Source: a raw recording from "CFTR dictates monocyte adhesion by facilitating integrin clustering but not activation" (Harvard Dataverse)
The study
The authors ask how CFTR, the channel mutated in cystic fibrosis, affects monocyte adhesion and the integrins that mediate it. Flow-chamber recordings were made on three days, with or without the chemokine CCL2 and with 0, 10 or 50 µM CFTR inhibitor.

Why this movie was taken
It is one of several fields of the condition without CCL2 (inferred from the folder label) and with 10 µM inhibitor (compound and timing not recorded), filmed on 2022-09-08. Monocytes, source not recorded, are in a chamber that the paper describes as coated with P-selectin and ICAM-1. 'Rolling' names the assay, not what each cell does. Transmitted light with DIC-like relief; nothing is labelled, so integrins cannot be seen. Dark bands at top and bottom appear to be channel walls. Flow runs right to left (inferred from motion); shear stress and time since flow began are unknown. 200 frames, 0.3 s apart, 0 to 59.7 s (every third raw frame; rate from the authors' sheets); about 0.97 µm per pixel (inferred). No registration or shading correction; the whole image shifts a few pixels between 30 and 33 s, probably a stage or focus adjustment. Cell density differs between fields.

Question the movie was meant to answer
How do monocytes treated with CFTR inhibitor, without CCL2, behave on the coated surface under flow: do they pass, roll, stop or detach, and how many are present over time?

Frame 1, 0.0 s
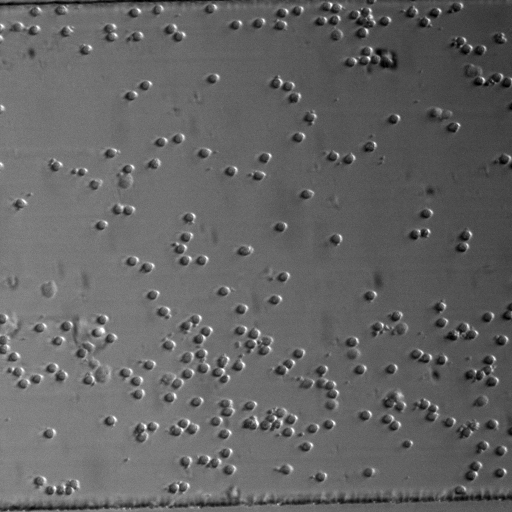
Monocytes leave the blood by a sequence of adhesive steps, and this chamber rebuilds the first ones without an endothelium. P-selectin on the floor binds PSGL-1 on the monocyte through fast, short-lived bonds that let a cell tether and roll. ICAM-1 binds the β2 integrins LFA-1 and Mac-1, which hold a cell firmly only once they shift toward their extended, high-affinity state. In vessels, chemokines such as CCL2 usually drive that shift; here CCL2 is apparently absent, so any arrest would have to rest on basal or selectin-triggered integrin activity (in neutrophils, P-selectin binding alone activates β2 integrins locally in under a second, PMC9692129), or on something that CFTR inhibition changes. The experiment asks whether treated cells pass, roll, stop or detach under flow.

At the start roughly 230 monocytes already lie in focus at the surface, so many have probably settled or tethered, though one frame cannot separate rolling from arrest. Nearly all are round and compact, with no obvious spreading or crawling shape. They are unevenly distributed, crowded in the lower half and along the upper wall, with many pairs and short chains, which could reflect uneven delivery or capture beside bound neighbours. Small particles cling to some cells, possibly platelets or cell fragments. About ten pale, low-relief bodies could be damaged or flattened cells, or cells still arriving out of the focal plane.

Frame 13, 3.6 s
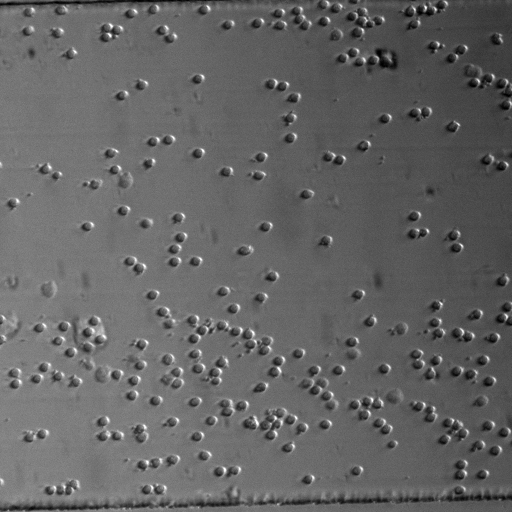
Most treated monocytes are rolling on the P-selectin, while a minority hold still. Cells that can be followed for the whole 3.6 s advance at a median of about 1.3 µm/s, with nine in ten below 4 µm/s, and roughly a quarter do not measurably move. That slow creep is probably far below the speed of free cells near the floor, and fits bonds forming at the leading edge and breaking at the rear. The still cells, some slightly oval, show that at least brief arrest occurs without added CCL2. Basal integrin activity on ICAM-1 could explain it, but so could dense selectin bonds.

Rolling is also interrupted. Near the lower wall, a small group loses its hold between 1.2 and 1.8 s, blurs as it skips about three cell diameters, and is rolling slowly again by 2.4 s.

Capture continues too: two pale bodies beside an upper stationary cell become a sharp, slow pair by 0.3 s, so they were probably cells just arriving at the floor. Other pale bodies stay fixed. Overall number is roughly unchanged.

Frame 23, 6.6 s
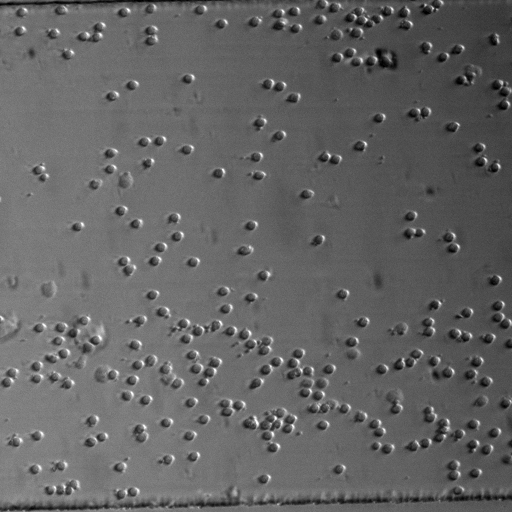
Most treated monocytes keep rolling, but the slow motion is punctuated by sudden releases and recaptures, so adhesion looks intermittent rather than steadily strengthening. The typical cell still creeps at about 1 to 3 µm/s, while some near the lower wall average 6 to 15.

Upstream in that region, a small group blurs around 5.7 s as it skips at roughly 90 µm/s or more, then is sharp and lined up beside bound cells by 6.0 s. One member soon skips again. Another cell lets go around 4.2 s and is recaptured within about 0.3 s, some 14 µm downstream. Probably too few selectin bonds remain at these moments to bear the drag, and new ones catch the cell downstream; disturbed flow or contact with bound cells may help.

Roughly a quarter of the cells, including an oval one near mid-channel, hardly move over the interval, and a cluster at the lower wall stays put as neighbours skip. This strengthens the case for firm arrest in a minority, but cannot identify integrins as the cause. Overall number remains similar, near 250 with pale bodies included.

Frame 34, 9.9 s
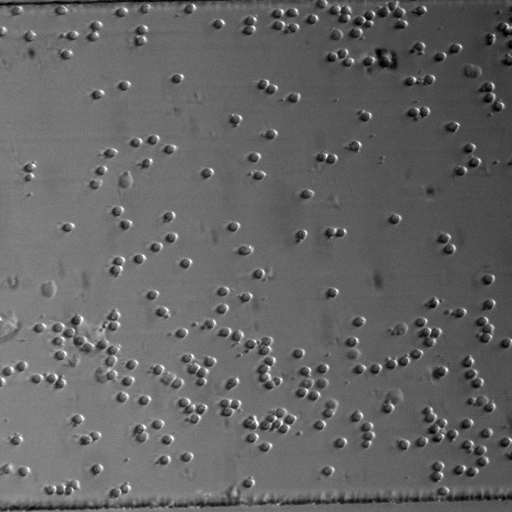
The monocytes still mostly roll, and release followed by recapture now also shifts them into strings and clusters. Most creep at about 1 to 4 µm/s, but at mid-channel a touching pair lets go after 6.6 s. By 6.9 s it has travelled about 75 µm (roughly 250 µm/s), lies just upstream of a slow roller, and then barely moves. Because the two land still touching, they probably adhere to each other.

In the crowded lower half, two cells leave one chain in turn, after 8.1 and 8.4 s. One crosses a stationary trio as a blurred body at 8.7 s, and by 9.3 s both lie just downstream of that trio, beside another held cell and about 100 µm or more from where they began.

Landing beside bound cells favours local help: slowed flow around them, or cell-to-cell tethering, which in other leukocytes can use L-selectin on one cell and PSGL-1 on another (PMC5437312). Crowding alone would also make some such landings likely.

Several dozen cells, including the oval one, have now held for 9.9 s without visible spreading. Overall number has edged up slightly, to about 250, with cells still appearing at the upstream edge.

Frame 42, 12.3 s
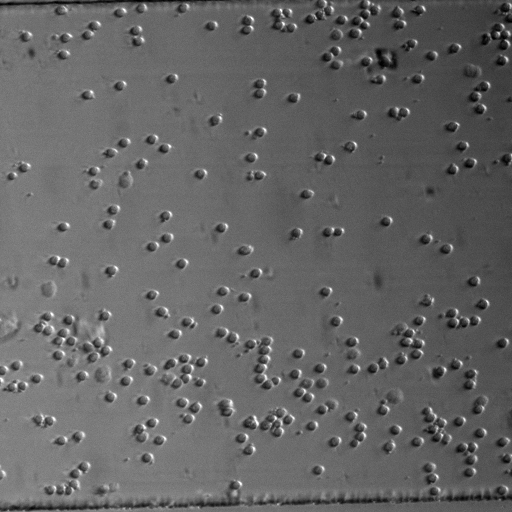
The monocytes still roll rather than settling into arrest, and contact between cells now appears able to break adhesion as well as favour capture. At mid-channel, downstream, a cell skips about 30 µm by 10.8 s and joins a slow pair. Between 11.7 and 12.0 s the newcomer and its nearest neighbour leave together, landing still touching about 45 µm on, while the third cell holds. They probably adhere to each other, and the newcomer's added drag may have overloaded its neighbour's selectin bonds; chance release remains possible.

In the lower half, a cell probably loses its hold by stages, covering about 110 µm between 10.2 and 11.1 s in growing jumps, is caught again and then rolls up against a slower cell by 12.0 s. In an upper doublet, the trailing cell swings alongside its partner without separating, consistent with unequal anchorage and cell-to-cell adhesion.

Several dozen cells, including the oval one, have held for 12.3 s without visible spreading. Captures slightly outnumber losses: the count is some 15 above the start.

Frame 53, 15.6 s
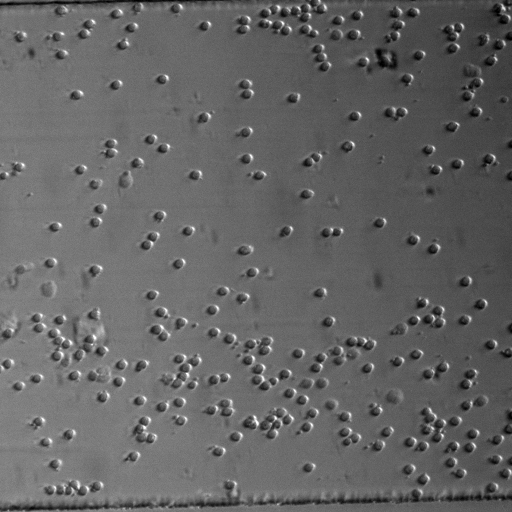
The monocytes keep rolling, and held cells now act as obstacles as well as neighbours: moving cells lodge against them. In the lower half, three touching cells beside a pale, fixed body roll off together, mostly in one jump of about 15 to 20 µm between 12.9 and 13.2 s, and two of them stop at once while the third rolls on to about 13.8 s. Cells from this group form a short row on the upstream side of a stationary cell by 15.0 s that persists to 15.6 s. The held cell probably blocks the others and shields them from flow, so their slowing need not reflect integrin activation. At the lower wall, blurred cells likewise seem to join the upstream end of a stationary string.

In a nearby doublet, one cell probably swings past its anchored partner after 13.5 s and separates downstream by 15.6 s, so cell-to-cell contact can also be transient.

Roughly 40 cells, including the oval one, have held for 15.6 s without spreading; the isolated ones among them are better candidates for true arrest than cells lodged in rows. The count is about 20 above the start.

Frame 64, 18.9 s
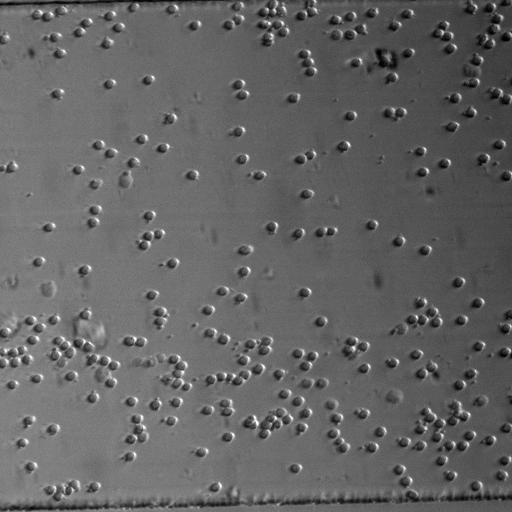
The monocytes remain mostly in slow rolling, but capture against neighbours now proves fragile as well as helpful. In the lower half, a blurred, closely spaced string reaches a slow cell around 16.8 s and has left by 17.1 s; by 17.4 s several new cells lie clustered far downstream. If these are the same cells, they travelled roughly 120 µm in at most 0.6 s, probably almost unbound. A second string lodges against that slow cell by 18.3 s. By 18.9 s the slow cell has left its place, and new cells sit just downstream against another slow roller and a pale body. The string's combined drag may have broken its selectin bonds, though collision or chance release could also explain it.

Not every row fails: another grows upstream of a slow pair by 16.8 s and persists.

A few dozen cells, including the oval one, have now held for 18.9 s without spreading. The count keeps creeping up, to about 25 above the start, so captures slightly exceed losses.

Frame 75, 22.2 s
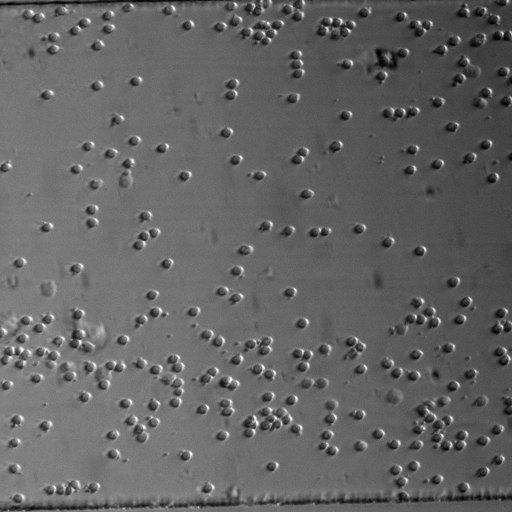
The monocytes still mostly roll, at about 1 to 4 µm/s, and recapture clearly does not require a bound neighbour. In the upper, downstream part, an isolated cell carrying small particles lets go after 21.9 s and by 22.2 s is sharp again roughly 35 to 40 µm on, with no cell touching it. The P-selectin surface alone can therefore probably re-tether a cell, so crowding may assist capture without being necessary.

Neighbours still collect cells. In the lower half, a touching pair splits by 19.2 s: one member skips about 40 µm by 19.5 s and lodges against slow cells beside a pale body, while its partner rolls on. Upstream, a third cell joins a nearly stationary pair by 21.6 s. The row that had persisted upstream of a slow pair has now broken into smaller groups, so such assemblies are also transient.

A few dozen cells, including the oval one, have held for 22.2 s without visible spreading, consistent with arrest in a minority. The count is about 30 above the start.

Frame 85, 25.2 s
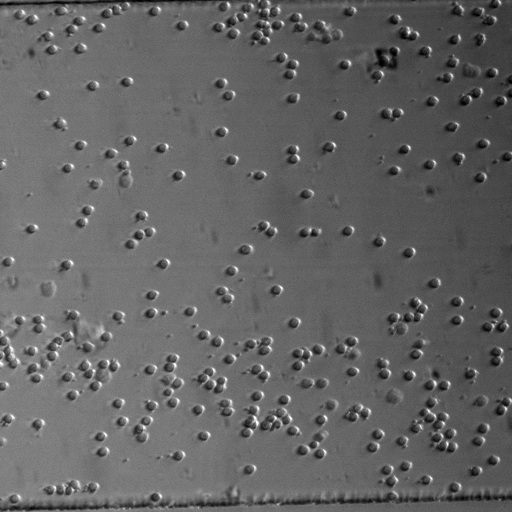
The monocytes are still rolling, and a single cell can go through the release-and-capture cycle repeatedly. The isolated particle-carrying cell that had just re-tethered lets go again: it skips about 35 µm between 23.1 and 23.7 s, again lands with no neighbour, then creeps. Its integrins have therefore probably not converted its selectin tethering into lasting arrest.

Groups also let go. In the lower half, blurred cells pass a pale body at 23.7 s, and by 24.3 s about three sharp cells surround a previously lone slow cell. They probably came from the cluster about 50 µm upstream, whose downstream edge has lost cells, so one anchored cell can seed a new cluster. Near the upper wall, a compact group of about nine disperses, and by 25.2 s several bodies, just coming back into focus, sit a short way downstream, so some members are probably being recaptured together.

The oval cell and a few dozen others have now held for 25.2 s without spreading, so the split between a mobile majority and a held minority persists. The count dips slightly over this interval, to about 260.

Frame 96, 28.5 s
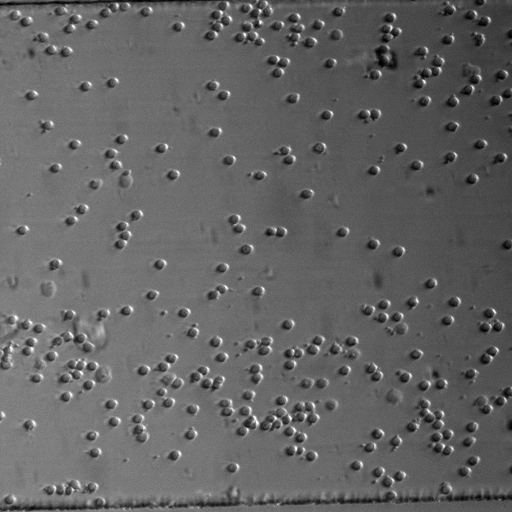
The monocytes still mostly roll, and whole groups can now be seen moving between adhesion sites without coming apart. In the lower half, a compact group of about four lets go and by 25.8 s lies roughly 45 to 50 µm downstream beside a larger cluster, where it stays nearly still to 28.5 s. At mid-channel, a touching pair holds until 27.9 s, then skips about 20 µm and is sharp again by 28.5 s, still touching and with no neighbour. Cell-to-cell adhesion probably keeps these groups together while the P-selectin floor re-tethers them.

Other groups are looser. Upstream in the lower half, cells beside a pale body roll away at different speeds and spread apart by 27.0 s, suggesting unequal anchorage. In the upper, upstream region, a blurred string passes at 27.3 s, and by 28.5 s two extra cells sit among slow rollers just downstream, probably captured from it.

A few dozen cells have held for 28.5 s, but not all keep their shape: of two oval held cells near mid-channel, one has rounded up without leaving its place, while the other is unchanged. The count is back to about 265.

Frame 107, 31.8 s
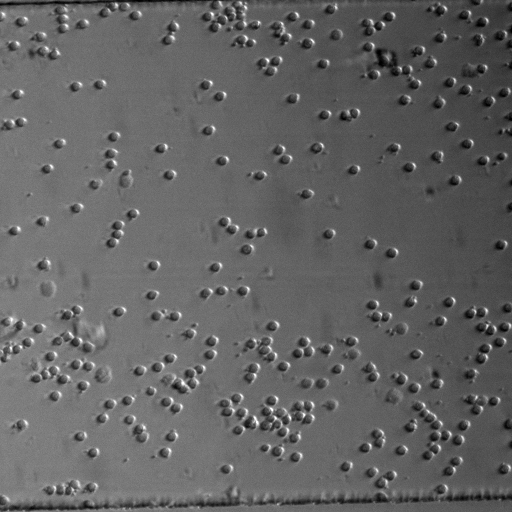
The monocytes mostly continue slow rolling, and the interval gives a clearer case of contact ending slow rolling. In the upper, downstream region, an isolated particle-carrying cell, probably the one that skipped twice before, creeps at about 3 µm/s until 30.3 s. At 30.6 s a second cell has caught it and sits touching on its downstream side. After 30.9 s the first cell lets go, skips about 25 µm past the newcomer and by 31.2 s lies on the newcomer's downstream side, still touching; both then creep again. The newcomer's impact and pull probably strained the first cell's selectin bonds, and adhesion between the two, or the newcomer's own tethers, may have caught it, though chance timing cannot be excluded.

Contact does not always dislodge a cell. Near the upper wall, a newcomer appears beside a slow cell around 29.7 s, probably from a cluster about 55 µm upstream, and both stay. The mid-channel pair advances about 25 µm, mostly between 29.7 and 30.0 s, and slows just upstream of another pair. Outcome may therefore depend on how well the first cell is anchored.

Roughly 30 cells have held for 31.8 s, among them the oval cell that has kept its shape and the one that has become round. The count is about 270.

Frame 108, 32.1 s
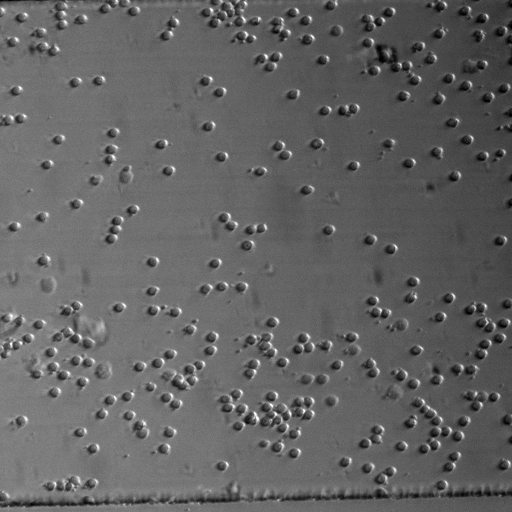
Over this 0.3 s the monocytes mainly keep creeping, with capture and release each seen once. Cells and channel wall shift together by about 4 µm sideways to the flow, so that displacement comes from the image, not from migration. With it set aside, nearly all cells advance no more than about 2 µm downstream, and only a few reach 3 to 4 µm (about 10 to 13 µm/s), probably on fewer selectin bonds.

In the lower half, the middle cell of a short slanting row of three disappears while its neighbours barely move. Touching cells can therefore be anchored separately, and this release did not drag the others loose; a blurred body beside the row may be the released cell. Farther upstream, a sharp cell newly appears about 15 µm downstream of a held cell, probably just captured, though its origin is not visible.

The two cells near mid-channel that began as oval, one of them now round, are still held at 32.1 s. Overall number is similar.

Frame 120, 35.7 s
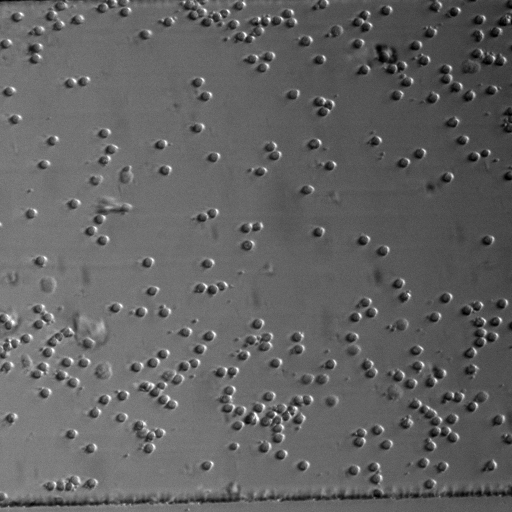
The monocytes still mostly roll, and slow rollers again collect cells released just upstream. In the lower half, cells slide off a pale body after 32.1 s and by 33.3 s lie against a formerly lone slow cell, having moved about 20 to 30 µm. That slow cell advances only a few micrometres over the whole interval, and the new string persists to 35.7 s, so it was probably anchored well enough to bear the contact.

Farther downstream, another small group, first sharp beside slow cells at 33.6 s, skips on about 35 µm by 34.2 s (roughly 60 µm/s), then rolls more slowly and has gone by 35.1 s. Its few selectin bonds probably failed under shared drag. A mid-channel pair shows gentler coupling: it rolls about 20 µm while its members rotate around each other without parting, consistent with cell-to-cell adhesion and unequal anchorage.

Roughly 30 cells, including the oval one that has kept its shape, have held for 35.7 s without spreading. Overall number is unchanged over this interval, near 270.

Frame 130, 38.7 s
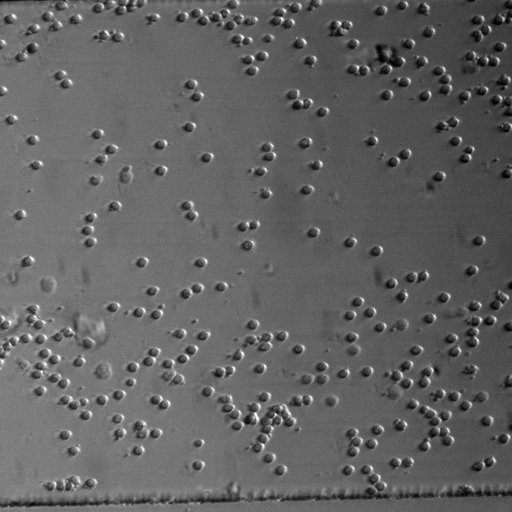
The monocytes still mostly roll, and groups now come apart because their members hold to the floor unequally. In the upper half, two cells of a touching trio leave their partner. They blur at 38.1 s and by 38.7 s lie, still touching, against a held cell about 20 µm from where they began, while the third cell stays. In the lower half, a doublet parts after 37.8 s: its leader rolls ahead while the trailing cell barely advances. Cell-to-cell adhesion probably yields when one partner has more selectin bonds to the floor.

Capture also varies in strength. A streaked body is a sharp cell by 36.3 s with no neighbour touching it, then creeps at about 2 µm/s. Farther upstream, a particle-carrying cell that left its neighbour speeds up from about 13 to 60 µm/s between 37.5 and 38.7 s, passes right over the edge of a held cell without dislodging it, and ends touching its downstream side, so it was probably tethered by few bonds.

Roughly 30 cells, including the oval one that has kept its shape, have held for 38.7 s without spreading. More cells arrive than leave: the count rises to about 280.

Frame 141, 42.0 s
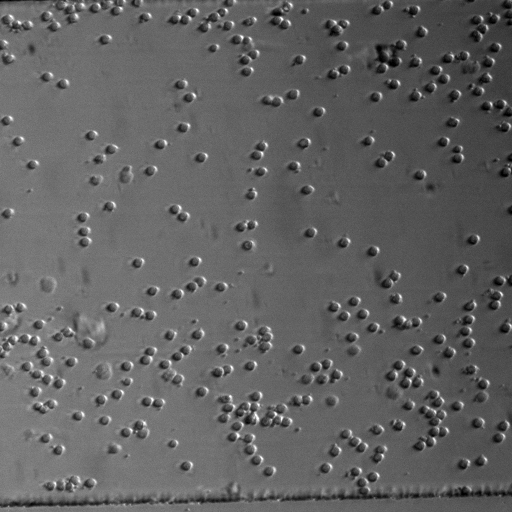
The monocytes still mostly roll, and a well-anchored cell can serve as a temporary docking site used in turn. In the lower half, the leader of a doublet catches a slow cell by 39.9 s and is gone by 41.1 s. Its former partner occupies that place by 42.0 s, while the slow cell advances only about 4 µm. Such contact is brief and probably mechanical, needing no integrin activation.

Nearby, a blurred body seen upstream at 38.7 s was probably captured among three slow rollers by 39.0 s; the new cell then slips past them and creeps ahead. Between 41.4 and 42.0 s, at least two cells from an upstream string skip roughly 40 µm and lodge against a pale, fixed body.

In the upper half, the pair that had just lodged against a held cell skips on about 20 µm, still touching, supporting strong cell-to-cell adhesion but weak floor anchorage.

Roughly 30 cells, including the oval one that has kept its shape, have held for 42.0 s without spreading. The count is about 285, some 50 above the start.

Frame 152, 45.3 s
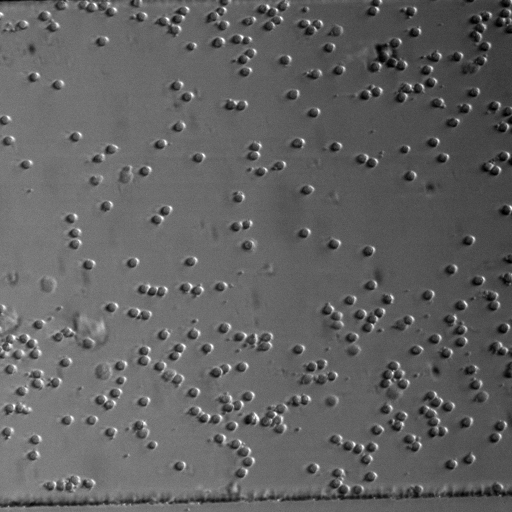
The monocytes still mostly roll, and cell-to-cell adhesion proves durable in one pair but brief in another. In the upper half, the pair that had already moved between sites intact creeps until 45.0 s, then skips about 25 µm by 45.3 s. It lands still touching and with no neighbour, so its bond probably outlasts its selectin tethers to the floor.

At mid-channel, another pair swings into line with the flow and parts by 43.8 s. Its leader is gone by 44.1 s, while the trailing cell stays. A body appearing at that moment beside a held cell roughly 145 µm downstream is probably that leader; it passes without dislodging the held cell, and by 45.3 s touches a slow roller. A well-anchored cell can therefore survive contact without retaining the passer.

In the lower half, about three cells lodge among slow rollers by 42.6 s, and that cluster remains enlarged.

Roughly 30 cells, including the oval one that has kept its shape, have held for 45.3 s without spreading. The count is about 290.

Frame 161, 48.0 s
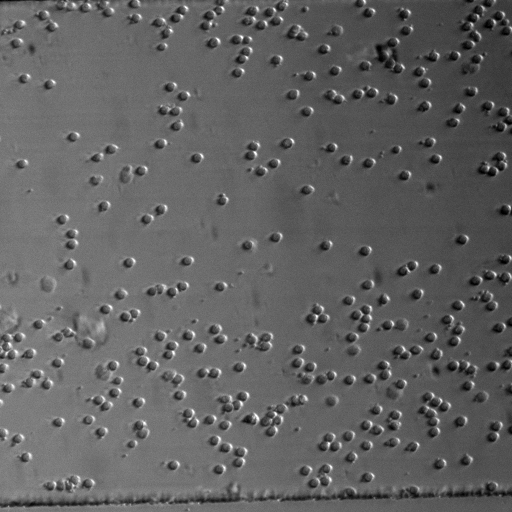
The monocytes still mostly roll, and new captures go straight into slow rolling even away from a bound neighbour. In the lower half, a touching pair newly appears by 45.9 s and then creeps at about 2 µm/s through 48.0 s, no slower than the average roller. Selectin bonds alone could account for this, so it gives no sign of arrest; local integrin help cannot be excluded.

The well-travelled upper pair is caught less firmly. It streaks downstream at 46.8 s, is sharp beside slow cells by 47.1 s, then skips another 25 µm or so between 47.4 and 47.7 s and stops, still touching. Contact with neighbours therefore does not ensure stable tethering. A mid-channel pair lets go after 46.8 s without disturbing the held cell nearby; its destination is unclear.

That held cell, one of the two that began as oval, now changes: a broad, pale fringe starts to show on its upstream side from about 47 s, which could be spreading or early loss of its membrane barrier. The other oval cell and a few dozen more have held for 48.0 s without spreading. The count is about 295.

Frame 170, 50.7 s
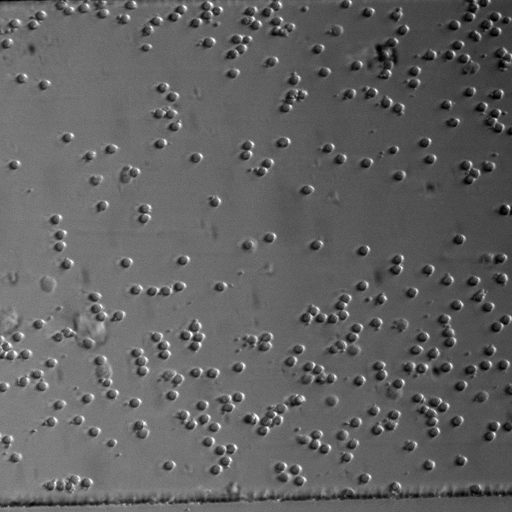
The monocytes still mostly roll, and clusters now grow by linking neighbouring groups. In the lower half, several cells of an upstream chain roll about 20 µm and by 49.8 s lie against a slow trio, forming a continuous string that persists to 50.7 s. Nearby, two rolling cells reach two slower ones to make a compact foursome. The slow cells probably have enough selectin bonds to bear this contact.

Release need not end in a clean stop. A small group between these clusters and the upstream edge lets go after 48.0 s, moving at up to about 65 µm/s before it crosses a pale, fixed body. It is sharp by 49.2 s but still moving, and nearly stops only by 50.4 s beside slow cells. This gradual braking fits bonds accumulating over about a second, with possible shielding by neighbours.

The once-oval cell with the pale fringe keeps its place, and the fringe is wider. The other oval cell and a few dozen more have held for 50.7 s without spreading. The count is nearly 300.

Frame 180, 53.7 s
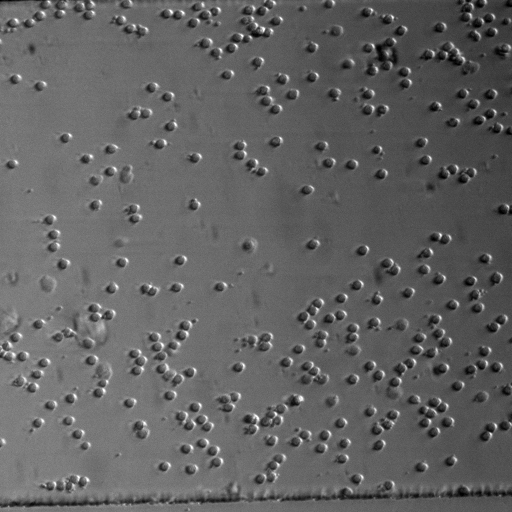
The monocytes still mostly roll, and two contacts in the upstream half end differently. A rolling cell moving at about 13 µm/s reaches a slow trio by 52.2 s. Over the next 0.9 s it and the trio's leader move ahead together at roughly 10 to 20 µm/s, up from about 3 µm/s for that leader, while the other two barely move. The leader's selectin bonds probably could not bear the added drag, and its neighbours were better anchored.

Nearer mid-channel, a fast cell passes a slow roller around 52.8 s, but is caught on its downstream side by 53.1 s and stays touching. Because it had already gone past, brief cell-to-cell tethering fits better than simple blocking, though shielding could contribute. Nearby, a blurred body is probably the cell captured about 50 µm downstream by 51.0 s without touching a neighbour.

The once-oval, fringed cell is broadening into a pale, low-relief body. A passing roller touches it from 51.9 s and leaves after 53.4 s without dislodging it, so it remains attached. The other oval cell and a few dozen more have held for 53.7 s without spreading. The count is about 300.

